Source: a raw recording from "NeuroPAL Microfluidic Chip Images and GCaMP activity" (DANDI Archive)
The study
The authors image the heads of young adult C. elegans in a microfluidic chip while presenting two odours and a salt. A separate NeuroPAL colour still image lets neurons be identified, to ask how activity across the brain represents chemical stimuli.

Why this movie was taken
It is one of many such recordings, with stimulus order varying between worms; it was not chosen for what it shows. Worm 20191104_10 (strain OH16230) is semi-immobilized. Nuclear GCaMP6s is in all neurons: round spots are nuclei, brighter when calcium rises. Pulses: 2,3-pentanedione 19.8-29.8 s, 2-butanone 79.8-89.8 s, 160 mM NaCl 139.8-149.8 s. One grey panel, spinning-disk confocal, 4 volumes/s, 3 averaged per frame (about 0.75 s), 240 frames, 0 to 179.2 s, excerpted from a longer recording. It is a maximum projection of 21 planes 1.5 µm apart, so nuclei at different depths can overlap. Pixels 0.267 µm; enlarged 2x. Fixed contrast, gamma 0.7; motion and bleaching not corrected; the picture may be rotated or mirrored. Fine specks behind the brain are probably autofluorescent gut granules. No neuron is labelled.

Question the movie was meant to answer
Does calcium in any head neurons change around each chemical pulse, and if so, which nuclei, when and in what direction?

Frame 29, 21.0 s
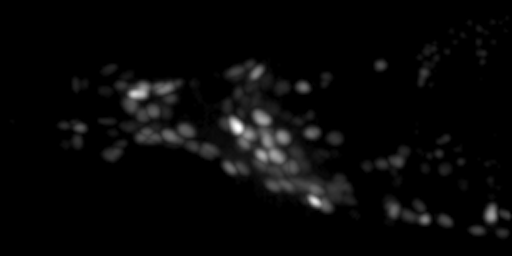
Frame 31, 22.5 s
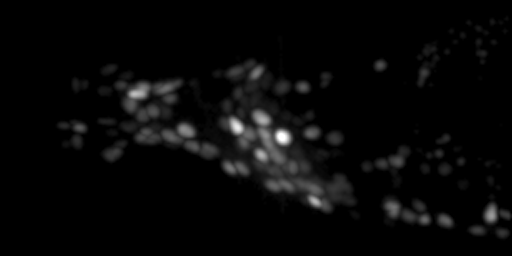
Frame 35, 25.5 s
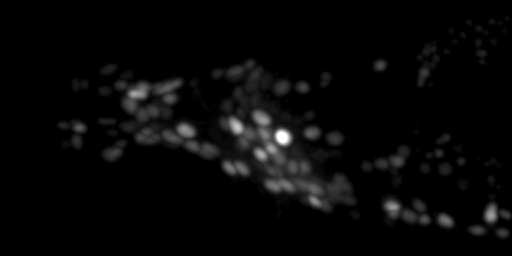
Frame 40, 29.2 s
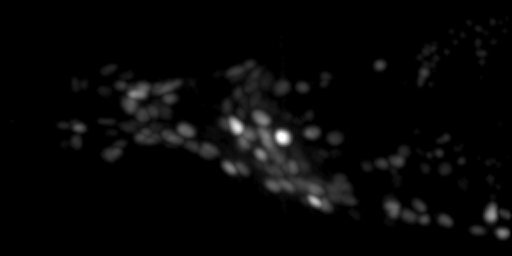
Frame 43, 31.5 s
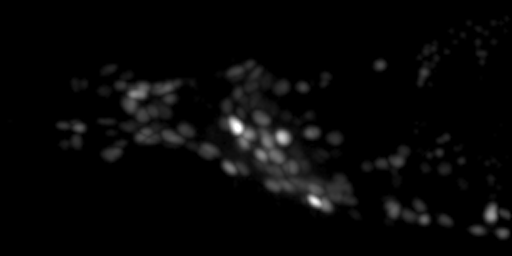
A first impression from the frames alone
A further neuron seems to lose calcium in every pulse, including salt when the network does not switch. Seen: before each pulse this spot is a compact round nucleus. During 2,3-pentanedione (22.5-30.0 s) and salt (143.2 and 148.5 s) only a narrow oblique streak remains there, and the round profile returns after removal (31.5-35.2 s, 153.0 s). In butanone it also fades, and it does not return until about 118-120 s. The earlier notes assigned its dimming to network state, but during salt the ventral row and the opposing set barely change. Inference: the round cell is suppressed by stimulus and released after removal, so it may be another off-type sensory neuron or an interneuron inhibited by the responder. Like the large off cell, it does not recover promptly after butanone. Brightening of the elongated nucleus could contribute to the shape change.

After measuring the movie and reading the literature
Salt "streak" is mostly an overlapping cell brightening
In one worm, a round nerve cell that seemed to go quiet for every chemical dims strongly around two odours but only by about a tenth in the single salt pulse, when a brightening cell that overlaps it makes it look like a thin streak.

What is missing comes first. The round nucleus and its neighbour overlap in a maximum projection, the cells are unnamed, and there is one worm with one pulse of each chemical. Single-plane traces could not be had, and the pair could not be matched in any of the five other movies. The cause of the odour dimming is therefore inferred, not tested.

What is seen: the round spot becomes an oblique streak in pentanedione and salt and turns round again; in butanone it fades and returns only near 120 s. Small movements would make under a quarter of the brightening at the streak's top. That brightening belongs to a second source, E, up and to the left of the round nucleus R. It rises in three of three pulses, peaking at the same pixel.

R behaves differently. On pixels it dominates, it falls to about 0.60 in pentanedione and 0.66 in butanone, but to 0.86 in the single salt pulse, or 0.93 of its level afterwards. Where R peaks, the salt streak still has 33 of its earlier 38 units. So the salt streak is mainly R, slightly dimmed, with E bright on its edge. Projection directly produces this appearance. Frame averaging and the excerpt do not, although the excerpt limits us to one pulse of each kind.

Whether R is driven by network state or by the odours is less clear than I first wrote. For state: R and two bright state cells reach half their return at the same frame after butanone, when no stimulus changes, and in salt, with no switch, R changes little. Against it: R falls at the onset of both odours. In butanone the state cells start by 78 s, but R only at 80-81 s. Away from the big transitions R does not follow the state cells consistently (correlation with B above 0.4 in two of six stretches) and follows the large off cell better (four of six). In salt R is also lower than the state cells predict, 29.6 against 35.2.

The small salt dip is real in the pixels but not securely R's own. Nine of 69 head nuclei dip more. My earlier stimulus-free comparison was in effect one window. Adding the off cell and other neighbours to the prediction removes the shortfall, as either shared light or shared activity would. Unmixing methods give dip scores of 3-21%, and one fit a third.

State groups that switch with little relation to stimuli are known from NeuroPAL recordings, as are ON and OFF sensory clusters. The source papers could not be read. I keep one main claim: in one of one salt pulse, most of the apparent loss is overlap. A clear loss of R in its own plane during salt would overturn it.

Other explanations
1. R is itself suppressed by stimulus, strongly by odours and weakly by salt (about 30%). For: falls near onset in 3 of 3 pulses (21.0, 81.0, 142.5 s); salt shortfall against B/V; additive fits. Against: salt loss far smaller than PD; no prompt return after butanone; at 121.5 s it returns without a stimulus change.

2. R is always flat and only E changes: excluded for PD and butanone (R's left part falls to 0.54 and 0.53); not excluded for salt.

3. The small salt dip is light shared from neighbours (about 55% for that dip). O falls to 0.48 of before and C to 0.72; R's ratio goes from 0.95 on the far left to 0.87 facing O. Adding O to the regression cuts the shortfall from 5.6 to 2.5, and adding C and M removes it (+1.4). This cannot tell shared light from shared activity.

4. Motion, focus, bleaching: motion makes at most 4.9 of 22.8 units. Focus was not tested separately. R and E are not saturated; A is in the odours.

5. E is more than one cell: same peak pixel in 3 of 3 pulses argues against, but a projection cannot prove it.

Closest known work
PMC13690342 (opened), nearest: NeuroPAL worms in a chip given 1-octanol pulses; AVA, AVE, AVD, RIM, AIB and AIZ switch state together with AVB/AIY opposite, with no obvious relation to the stimulus. Same: group switching with an opposing set. Different: odour, pulse length; our cells are unnamed and R's link to the group is weaker than I first wrote.

PMC13661047 (opened): ON and OFF sensory clusters separate from anticorrelated, long-lasting AVA and RME clusters. Different: bacterial stimuli.

PMC6894930 (opened): AWC and ASK inhibited by diacetyl, the known kind that rival 1 would join.

Left as new: nothing established; only the possible small salt dip in R is unexplained.

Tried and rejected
Single ROI at R's centre: contaminated by E, and by M (272,149) in late butanone. Max-model per frame: residuals rise in late butanone. Additive unmixing: result depends on E's template, so a range is given. The 21-window null of a check: withdrawn as independent evidence after a check. The overall 0.9 correlation with B and V: kept only as evidence of shared large transitions. Regression on neighbours: brings the salt shortfall to zero but cannot separate light from activity. Cross-worm screen: uninformative for this pair. A check failed on a software error.

